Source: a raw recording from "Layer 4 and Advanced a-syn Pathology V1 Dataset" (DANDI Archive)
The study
Alpha-synuclein preformed fibrils, which seed Lewy-like aggregates, were injected into mouse primary visual cortex (V1). Neuronal calcium was imaged there in vivo, in layer 4 at 3-6 months after injection and, in another mouse line, at an advanced stage of pathology.

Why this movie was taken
It is one of many runs in the collection, not chosen for its content and possibly uneventful. It is a spontaneous activity run in live Scnn1a-Cre:GCaMP8s mouse 1780, 5 months after injection; the file does not say whether this mouse got fibrils or was a control. Two-photon imaging shows GCaMP8s, a calcium indicator mainly in layer 4 excitatory neurons, which brightens when they fire and does not label aggregates. Left: fluorescence, fixed contrast. Right: dF/F in the same field against each pixel's 30th percentile in this clip, black 0% to white +72%; fine speckle is noise and embossed edges are tissue motion. The clip is 59.6 s (150 frames, about 0.4 s apart, each averaging 4 raw frames at 10 Hz), cut from the middle of a 3000-frame run, so very brief events are blurred. Frames were rigidly aligned and smoothed; bleaching was not corrected. Scale and depth are not recorded; the view may be rotated or mirrored.

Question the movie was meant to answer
What spontaneous activity, if any, do the labelled V1 neurons show, and how is it distributed over cells and time?

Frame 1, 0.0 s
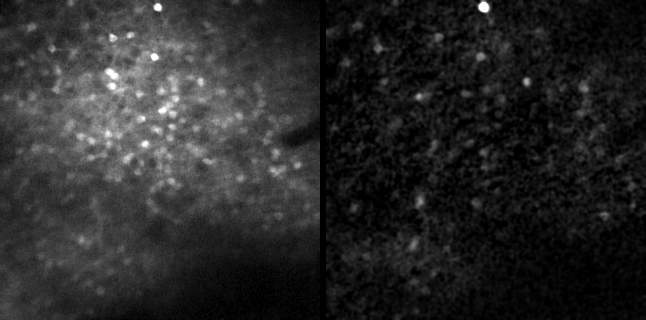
The labelled cells are mainly layer 4 excitatory neurons of primary visual cortex, the main cortical target of visual input from the thalamus. From other work, they amplify that input through recurrent connections, inhibitory interneurons hold them in check, and they pass activity on mostly to layer 2/3. Without a driven stimulus, thalamic drive, recurrent input and arousal state still make them fire. Each burst opens voltage-gated calcium channels, and GCaMP8s binds the calcium that enters and brightens; its signal then falls as calcium is pumped out and the sensor lets go. This run asks which cells fire spontaneously, and whether alone or together. Fibril-seeded synuclein could alter that balance, but this mouse's treatment is unknown and aggregates are not visible here.

At this moment activity looks sparse. One neuron at the field's margin is far above its own baseline, at the top of the dF/F scale, while perhaps a dozen other somata are modestly raised and scattered among quiet neighbours. Many somata that are bright in raw fluorescence barely register in dF/F, so their brightness probably reflects sensor expression, resting calcium or focus rather than current firing. The hazy glow between cells is probably neuropil and out-of-focus fluorescence, and the dark streak at one side is probably a blood vessel. One frame cannot show whether the raised cells are rising or decaying.

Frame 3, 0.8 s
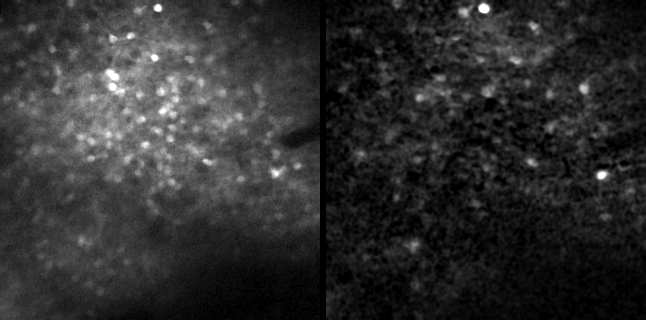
Different layer 4 neurons are switching on and off at different times, so firing here looks asynchronous rather than like one shared burst. Beside the probable vessel, one soma goes from near baseline to clearly raised within 0.4 s and to the top of the dF/F scale by 0.8 s; calcium is entering faster than it is cleared, probably from a run of spikes. A second neuron brightens by 0.4 s but has dimmed slightly by 0.8 s, while a third, already raised at the start, fades steadily, as expected once firing stops and calcium is pumped out. The margin neuron stays at the top of the scale, so it is probably still firing, although saturation hides its trend.

A few other somata, and the haze around them, look brighter by 0.8 s, perhaps from added neuropil input. Tissue motion leaves embossed edges in that frame, however, so I would not count the weaker rises as firing yet.

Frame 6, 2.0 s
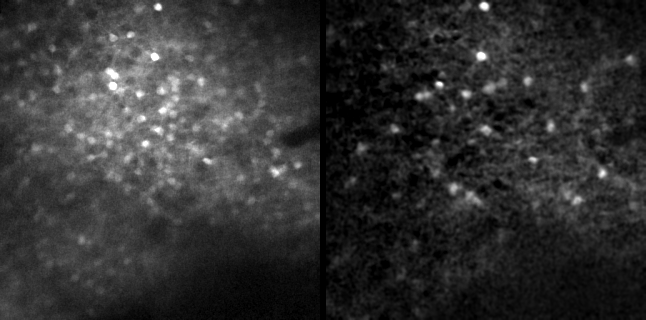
More layer 4 neurons become active over this interval, about 14 of some 200 cell-sized sites by 2.0 s, but they start at staggered times across the field, so this looks like loosely overlapping firing rather than one synchronous burst. The clearest recruit, in the densest group of somata, is only weakly raised at 1.2 s, moderately raised at 1.6 s and at the top of the dF/F scale by 2.0 s, probably a run of spikes loading calcium faster than it is cleared. Several others switch on at 1.6 s, one of them already very strong in that frame, and a few more at 2.0 s. Shared thalamic or recurrent drive could be nudging many cells, each reaching threshold at its own time.

Meanwhile the neuron near the vessel stays high through 1.6 s and has dimmed by 2.0 s, consistent with its firing slowing and calcium being pumped out. The margin neuron remains near the top of the scale. The diffuse rise between somata at 2.0 s could be neuropil activity, but tissue shifts slightly then, so I would not rely on it. Several weak rises from 0.8 s have faded, so that caution still holds.

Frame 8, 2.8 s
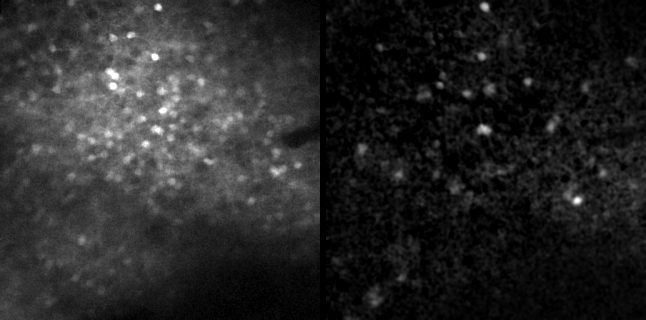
Most of the layer 4 neurons recruited by 2.0 s are now winding down, so the loosely overlapping bout of firing is probably ebbing. The brightest soma away from the margin loses dF/F at 2.4 s and again at 2.8 s, and many moderately raised cells fade too, including the neuron near the vessel. Falls over several hundred milliseconds fit slowed or stopped spiking, with pumps clearing calcium and GCaMP8s releasing it.

Two sites do not follow. A neuron close to the vessel-side cell, already clearly raised at 2.0 s, reaches the top of the scale by 2.4 s and stays high at 2.8 s, probably after a burst. In the dense group, an adjoining pair of somata, or one cell with a neighbour, simply holds its signal while others around it fade. Such different courses argue against a focus shift alone and support cell-specific timing.

The glow between somata also drops, perhaps because shared neuropil input has waned, though motion could contribute.

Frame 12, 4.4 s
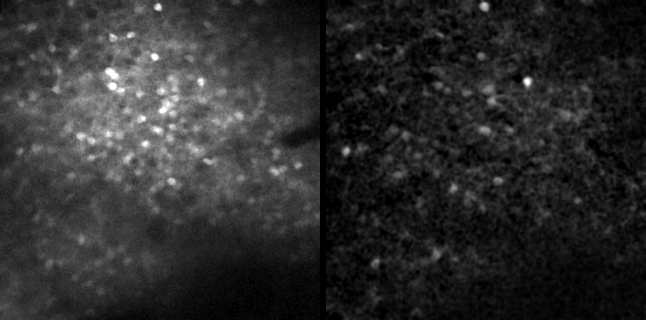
The layer 4 network stays in a low-activity phase, with the lead passing from one neuron to another. The vessel-side cell that peaked at 2.4 to 2.8 s loses much of its signal by 3.6 s and is near baseline by 4.4 s, a fall over about 1.5 s that fits firing having stopped while calcium is cleared. The adjoining pair in the dense group fades too, but keeps some signal.

One neuron at the edge of that group, weakly raised and dimming slightly until 3.2 s, jumps to the top of the dF/F scale by 3.6 s and remains there at 4.4 s. Its soma also brightens in raw fluorescence, so a burst followed by continued spiking, or calcium still clearing, is likely. Its neighbours do not rise with it, which argues for cell-specific firing.

At 4.4 s the haze and several peripheral somata brighten together, perhaps from renewed shared input, but the tissue shifts simultaneously, possibly in depth, so I would not call this a new bout yet.

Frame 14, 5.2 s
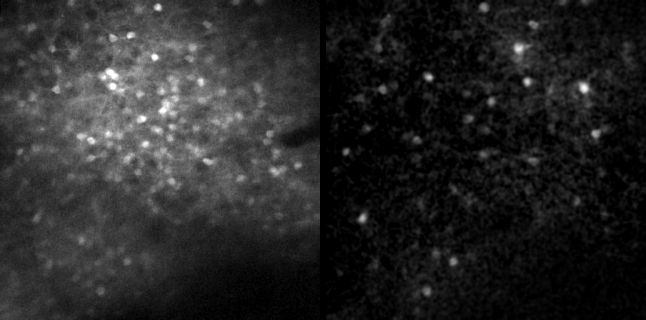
Several layer 4 neurons switch on within less than a second, so the quiet phase gives way to sparse, scattered recruitment. By 4.8 s one soma on each flank of the dense group has risen from near baseline, and one inside it reaches the top of the dF/F scale. The flank cell nearer the vessel brightens further by 5.2 s, as if still spiking, whereas the dense-group cell has already dimmed, as after a brief burst. At 5.2 s others join, including a strongly raised soma with a local halo, probably its own neurites or out-of-focus light, and a soma beside the vessel.

The edge neuron that led at 4.4 s is now dimming, consistent with calcium clearance. The general haze also falls as these somata rise, so the glow at 4.4 s did not build into a broad bout. Some peripheral cells also become newly visible in raw fluorescence while others fade, so a slight depth shift may contribute to the late rises.

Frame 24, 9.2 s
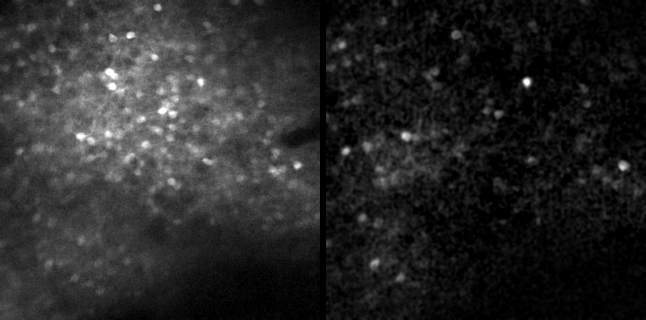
The layer 4 network stays in sparse, sequential firing, and the scattered recruitment at 5.2 s never builds into a shared bout. The soma with a halo fades into the background by 7.2 s, and its halo goes with it, which fits neurites or blur belonging to that cell. The flank cell nearer the vessel declines more slowly, over roughly 3 s, so it probably kept spiking at a falling rate while calcium was cleared.

New and returning leaders follow. A sparse-region soma peaks at about 60% dF/F at 5.6 to 6.0 s, and a neuron past the vessel flares at 7.6 s. A dense-group soma, faint at 7.2 s, is strong by 8.0 to 8.4 s and has lost more than half of that by 9.2 s, as after a short burst. The edge neuron that led at 4.4 s never fell silent: it stays moderately raised throughout, then climbs again to the top of the scale by 8.8 to 9.2 s, suggesting intermittent spiking capped by a second burst. Some cells therefore take more than one turn.

At 9.2 s another soma brightens amid a local patch of haze, possibly local neuropil input, though tissue movement could contribute.

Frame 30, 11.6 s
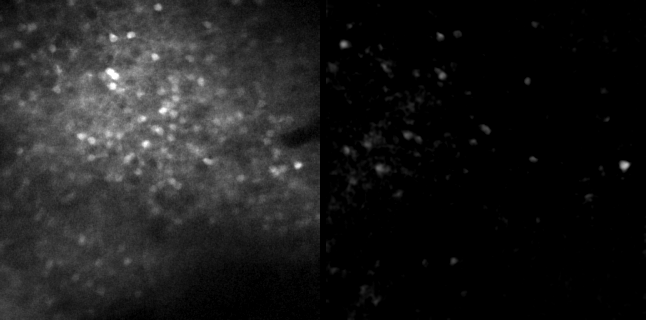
The layer 4 neurons pass activity among themselves again, then quieten by 11.6 s. The neuron between the dense group and the vessel stays near the top of the scale until about 10.0 s, then fades over roughly 1.5 s, consistent with firing having stopped and calcium being cleared. The soma in the hazy patch peaks at 9.6 to 10.0 s and declines similarly, outlasting much of the surrounding haze, so its own spiking probably explains its rise better than neuropil spillover does.

Timing differs between cells. One soma is faint at 9.2 s, peaks at 10.0 s and is nearly quiet by 10.8 s, suggesting a brief burst. Two others strengthen only by 10.4 to 10.8 s, and a neuron past the vessel regains signal by 11.2 s and stays bright.

At 11.6 s the background darkens almost everywhere at once. Shared neuropil input may have dropped, but so abrupt and uniform a change could also be a focus or light shift, which would exaggerate the late dimming of somata.

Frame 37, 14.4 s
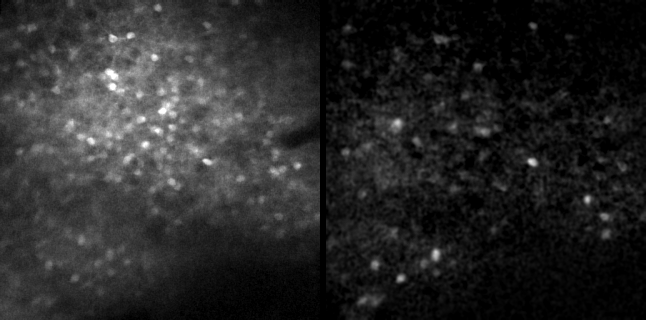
The layer 4 neurons stay quiet until about 12.4 s, then fire again one by one, with a looser, broader rise by 14.4 s. The neuron past the vessel fades from 11.6 s to low signal by 13.6 s, as expected when spiking slows and calcium is cleared. A dense-group soma rises at 12.4 s, peaks at 12.8 s and is weaker by 13.6 s, suggesting a short burst. Two cells on the vessel side, faint at 12.8 s, are strongly raised by 13.6 s. One remains high at 14.4 s, probably still spiking, while the other has begun to dim.

From 14.0 s, several somata in the sparse region far from the dense group brighten nearly together, and by 14.4 s haze has risen over much of the field. Shared input could recruit both cells and neuropil, but some somata appear in raw fluorescence as others fade, so a depth shift could produce part of this apparent synchrony.

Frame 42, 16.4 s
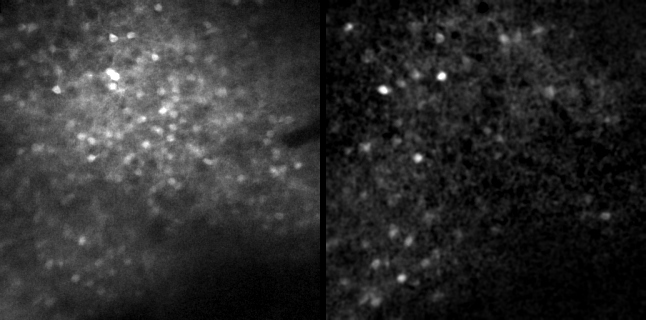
The layer 4 neurons hand activity to a new set of cells, while the broader weak rise comes and goes instead of building into a network-wide bout. Haze flickers from frame to frame and is stronger at 16.0 to 16.4 s than at 14.4 s, when several sparse-region somata are raised again; shared input could be recurring, though movement could add to it. The vessel-side cell that was still high is nearly quiet by 15.2 s, and the strongest soma in the sparse region fades more gradually.

A neuron on the far flank of the dense group climbs from faint at 14.4 s to the top of the dF/F scale by 15.6 s and stays there, probably through repeated spiking. Around 15.2 to 15.6 s, thin processes seem to extend from it, probably dendrites carrying calcium, although a slight depth shift could have exposed them. A second soma switches on at 15.2 s and holds near its peak through 16.4 s, so it is probably still firing.

One of the brightest resting somata rises modestly at 15.2 s, then reaches the top of the scale by 16.4 s, so high baseline fluorescence did not mean it was permanently silent. These staggered courses again favour cell-specific firing.

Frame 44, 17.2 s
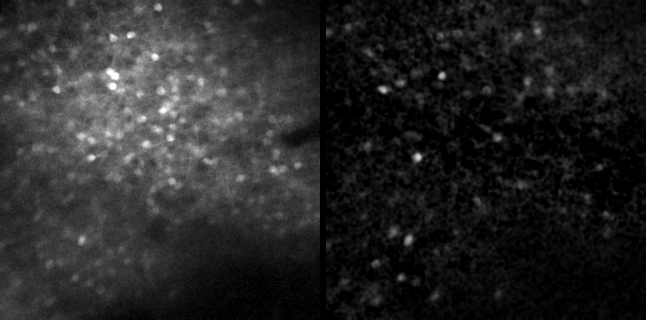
The layer 4 network is winding down from its 16.4 s peak, with one or two neurons taking over. The three strongest somata around the dense group, including the bright resting cell, hold through 16.8 s and then weaken together by 17.2 s, as expected if spiking has slowed and calcium is being cleared. One of them falls less than the other two, so it may still be firing. A margin soma is already much dimmer by 16.8 s.

A neuron inside the dense group, barely raised at 16.4 s, brightens by 16.8 s and largely keeps its signal, probably after a modest burst. In the sparse region, one soma strengthens by 17.2 s while a nearby one fades, so timing there is also cell-specific.

The haze across the dense group drops too, but remains slightly raised beyond it on one side. This uneven change could be waning local neuropil input, yet raw fluorescence shows some somata and processes coming into focus as others blur, so a depth shift probably exaggerates the shared decline.

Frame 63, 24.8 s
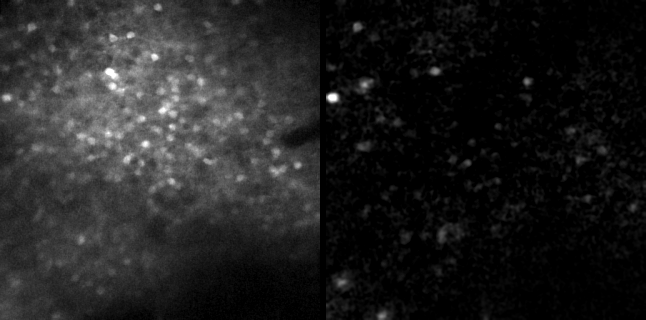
The layer 4 neurons give a second small bout near 18.8 s and run down to near quiet by 20.8 s, then a few cells, mostly toward one margin, take over. The two dense-group flank somata that were strong at 17.2 s decay until about 18.4 s, then rise again together at 18.8 to 19.2 s along with a neighbour, and persist although the haze collapses at 19.2 s. They probably fired a second burst, perhaps under shared local drive, before calcium was cleared over the next few seconds. The sparse-region somata are nearly silent by 20.8 s.

Two nearby somata on the vessel side of the dense group are active by 20.8 s, one of them the edge neuron that also led at 4.4 s. The other is quiet by 22.4 s while the edge neuron stays raised, so they may share a trigger yet fire for different lengths of time. A margin soma, not the one that was bright at the start, jumps from baseline at 22.0 s, reaches the top of the scale by 22.4 s and holds there through 24.8 s, suggesting sustained or repeated firing. Several cells near it rise in the same frame but largely fade by 24.8 s, perhaps after a shared local input.

Another dense-group soma is raised on and off from 18.0 to 20.0 s, quiet at 22.4 s, active again at 23.6 s and weak by 24.8 s.

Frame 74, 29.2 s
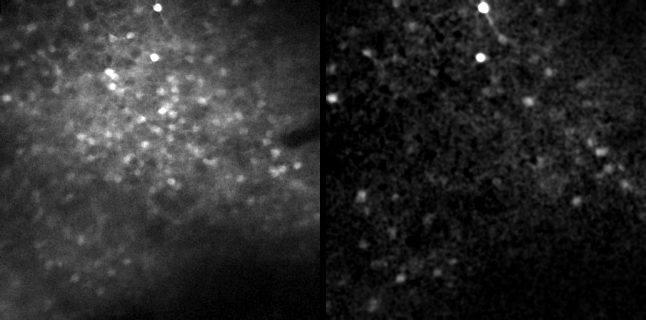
The layer 4 neurons fall almost silent by 26.4 s, then start a new sparse bout led by two neurons that have fired strongly before. The haze nearly vanishes in that lull, so low shared input is plausible, though a focus shift could exaggerate it. From 27.6 s several somata between the dense group and the vessel rise. One is already fading by 28.4 s, while another keeps climbing to 29.2 s.

One neuron at the edge of the dense group, the one that led at 2.0 s, jumps from near baseline to the top of the scale by 28.4 s, with thin processes radiating from it, probably dendrites loaded with calcium by back-propagating spikes. By 29.2 s its processes have faded but its soma has not, perhaps because thin dendrites clear calcium faster, or because they left focus. The second is the margin neuron that was bright at the start of the clip and silent around 25 s; it rises from 27.6 s and shows a similar process at 29.2 s. The same cells returning after long pauses suggests that some neurons are recruited more readily than others.

The newer margin soma dims through the lull, then brightens again, suggesting renewed firing. Cells near the vessel and haze also rise late, hinting at shared drive.

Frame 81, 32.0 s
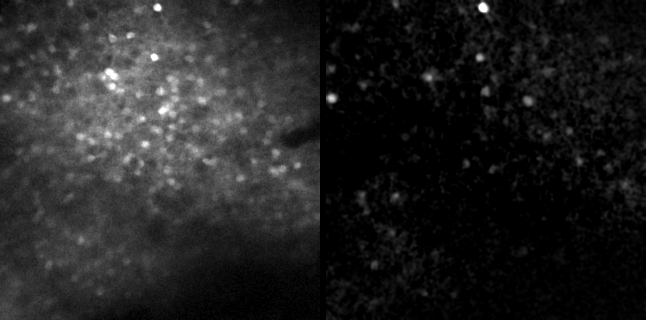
The new bout in layer 4 winds down without spreading, leaving a few persistent neurons. The neuron with the radiating processes stays at the top of the dF/F scale through 30.4 s, then declines steadily to a moderate signal by 32.0 s, as expected if its burst has ended and calcium is being cleared. The second strong neuron remains saturated throughout although its process largely fades by 29.6 s, so its soma probably kept firing or held a large calcium load. The newer margin soma dips at 29.6 s, saturates again from 30.4 to 31.2 s and is weaker by 32.0 s, probably after another burst.

Other participants are briefer. A dense-group soma switches on at 29.6 s and fades after 30.4 s, and sparse-region somata brighten with local haze at 30.0 to 30.4 s, then subside, perhaps after shared local input. Among the bright resting cells, one soma rises at 30.4 s and fades, and its neighbour rises only at 31.6 to 32.0 s, so two adjacent cells fire in turn.

Haze drops abruptly across much of the field at 32.0 s; waning neuropil input is possible, but a focus or light shift could contribute.

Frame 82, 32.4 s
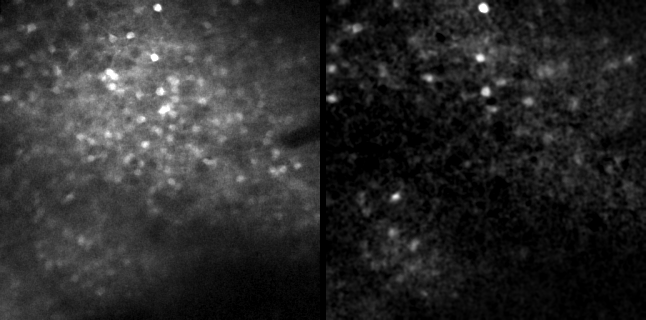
Firing in layer 4 picks up again in a few neurons, so the decline at 32.0 s was not the end of activity. In the dense group, one moderately raised soma climbs close to the top of the dF/F scale and brightens in raw fluorescence as well, probably after fresh spikes. The neuron that had shown radiating processes strengthens too, probably with a new burst, while another on the vessel side hardly changes, so the timing still differs between cells. In the sparse region, one soma rises sharply and two others brighten more weakly amid local haze, perhaps through shared local input.

One margin neuron stays saturated, while the other continues to lose signal gradually, as expected when firing has slowed and calcium is being cleared. Dark gaps open beside several somata and haze returns over much of the field, signs that the tissue moved. The smaller new spots next to the brightest dense-group cell may therefore be displaced or refocused cells rather than new firing.

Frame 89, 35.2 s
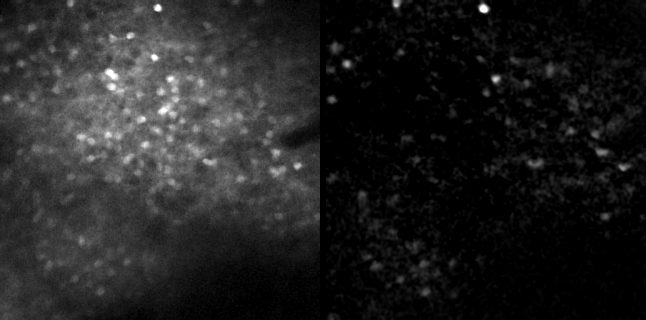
The layer 4 neurons hand activity from one to another again, and two adjacent dense-group cells show this clearly. The leading soma peaks at 32.8 s, dims, partly recovers by 34.4 s and is faint by 35.2 s. Its neighbour, weak at first, reaches the top of the dF/F scale by 33.6 s and stays high through 34.8 s, probably through repeated spiking. So at least this one of the nearby spots I doubted at 32.4 s now looks like real firing. The strong cell farther along the group fades gradually from 33.6 s, as expected once calcium entry slows.

Another soma toward the margin flares by 33.6 s with a thin process, probably a calcium-loaded dendrite, then decays. The long-active margin neuron dips by 33.6 s but brightens strongly by 34.4 s, suggesting a new burst. Sparse-region somata overlap at 32.8 to 33.6 s, then weaken, while several near the vessel stay modestly raised.

Haze collapses at 35.2 s, perhaps from waning neuropil input, though a focus or light shift remains possible.

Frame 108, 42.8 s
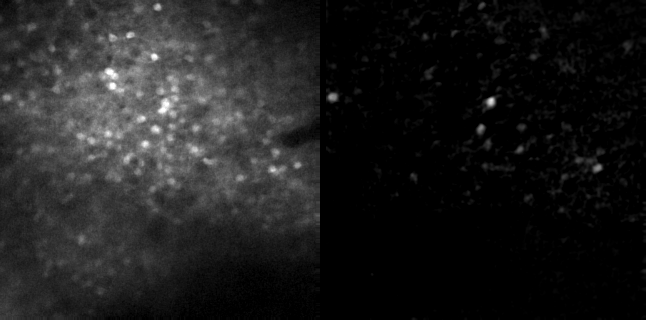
The layer 4 neurons near the vessel briefly fire together, then activity returns to single cells as the network quietens. About half a dozen neighbouring somata there are raised at 36.4 s amid some haze, which suggests shared local input. By 37.6 s only one has climbed to the top of the dF/F scale while most others weaken, so any shared drive produced unequal spiking. That leader then fades over about 3 s as calcium is cleared. Farther along, between the vessel and the dense group, another neuron jumps from baseline to the top of the scale at 36.8 s with a local halo, holds until 37.2 s and decays over roughly 2 s, as after a single strong burst.

Between the vessel-side cluster and the dense group, one neuron rises with the cluster at 36.4 to 36.8 s, subsides, and then bursts to saturation at 40.0 s before fading to faint by 42.8 s. A dense-group soma and a few scattered cells also peak at 40.0 s, perhaps under brief shared input; that soma dips, then brightens again by 42.8 s, perhaps firing anew. Both persistent margin neurons wind down, the original one from about 38.4 s and the newer one, after a renewed peak, from about 39.6 s.

The sparse region is silent by 41.6 s. Haze vanishes almost everywhere then, so a focus or light shift may exaggerate both that silence and the dense-group cell's dip.

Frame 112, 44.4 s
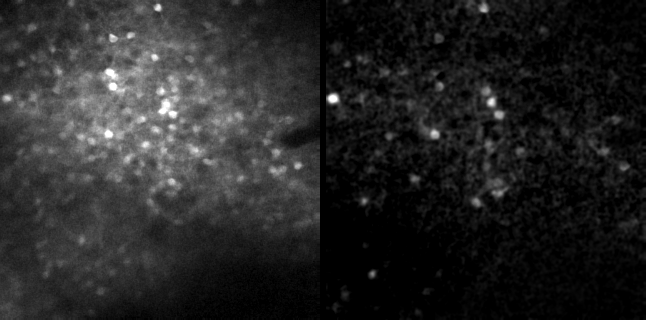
The layer 4 neurons come out of the lull into a new sparse bout, with neighbouring cells in the dense group firing in quick alternation. The soma that was brightest at 42.8 s dims as an adjoining cell brightens at 43.6 s; a third reaches the top of the dF/F scale at 44.0 s but drops sharply by 44.4 s, when the first two are strong again. Separate brief bursts would explain this order and fit shared local drive, but signals reversing within 0.4 s could partly reflect movement in depth.

Firer evidence comes from a margin neuron that climbs steadily to saturation by 43.6 s and stays there, probably spiking repeatedly. At 44.4 s a flank soma jumps from near baseline and brightens in raw fluorescence too, with faint local haze that may be its neurites. A small cluster beyond the dense group rises with it, and one sparse-region cell is active again. Haze also spreads, so shared input may be returning, though a focus or light shift remains possible.

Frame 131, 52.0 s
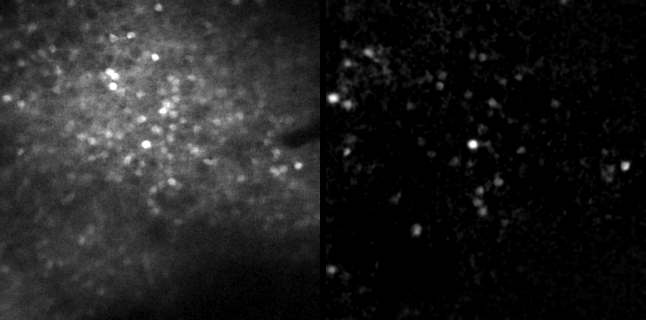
The layer 4 neurons carry the new bout through the dense group in overlapping turns, then settle into a few strong firers. The flank soma from 44.4 s is at its brightest by 44.8 to 45.6 s and nearly quiet by 48.0 s, as after a short burst. One of the alternating cells saturates at 45.6 to 46.8 s before declining over the next few seconds, so real spiking explains its signal better than the depth movement I suspected.

Two nearby neurons clearly overlap: the first saturates by 45.2 s, while its partner begins to rise about one frame later, saturates only at 46.4 to 48.4 s and shows a thin process, probably a calcium-loaded dendrite. Because onsets one 0.4 s frame apart are near the limit of this recording, shared drive, chance and direct or indirect synaptic links cannot be told apart. About 16 of some 200 sites are active together at 47.2 to 48.0 s, the broadest overlap so far, yet still a small fraction of the field.

At 50.0 s a sparse-region soma jumps from weak to very strong and then fades. By 50.8 s another dense-group soma and one near the vessel take over; the first stays bright to 52.0 s, while the second is already declining. The newer margin neuron dips at 46.8 to 47.2 s and recovers, suggesting renewed firing. Haze collapses at 51.6 to 52.0 s while these somata persist; lower neuropil input or a focus or light shift could explain it.

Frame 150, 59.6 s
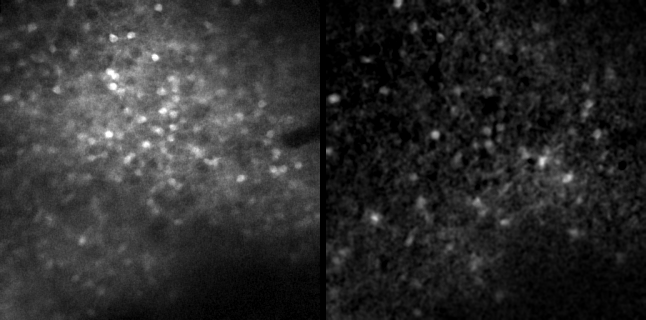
The layer 4 neurons keep passing activity from cell to cell and end the clip in a weak, diffuse rise rather than a synchronous burst. The dense-group leader loses a third to a half of its signal by 53.2 s and most of it by 54.4 s, consistent with calcium clearance. Meanwhile the neuron that showed radiating processes at 28.4 s fires again at 52.4 s. A soma just beyond the dense group climbs from faint at 52.0 s to strong at 54.4 s, is weak by 56.0 s and partly recovers at 58.4 s, suggesting two bouts of spiking.

At 56.0 s that returning neuron, another bright resting cell and several central somata are raised together, perhaps by shared input, but the tissue moves around then and nearly all have faded by 57.2 s. The newer margin neuron dips with them by 56.8 s, recovers at 57.2 s and dims again from 58.8 s, so its firing probably outlasts theirs. At 58.4 s several somata in and around the dense group rise.

Haze then spreads as new somata rise on the vessel side. Dark gaps beside cells show tissue movement, so renewed neuropil input is uncertain. Over the minute, spontaneous firing was sparse, staggered and unequal, with a few persistent or recurring cells; this run cannot link that pattern to synuclein.

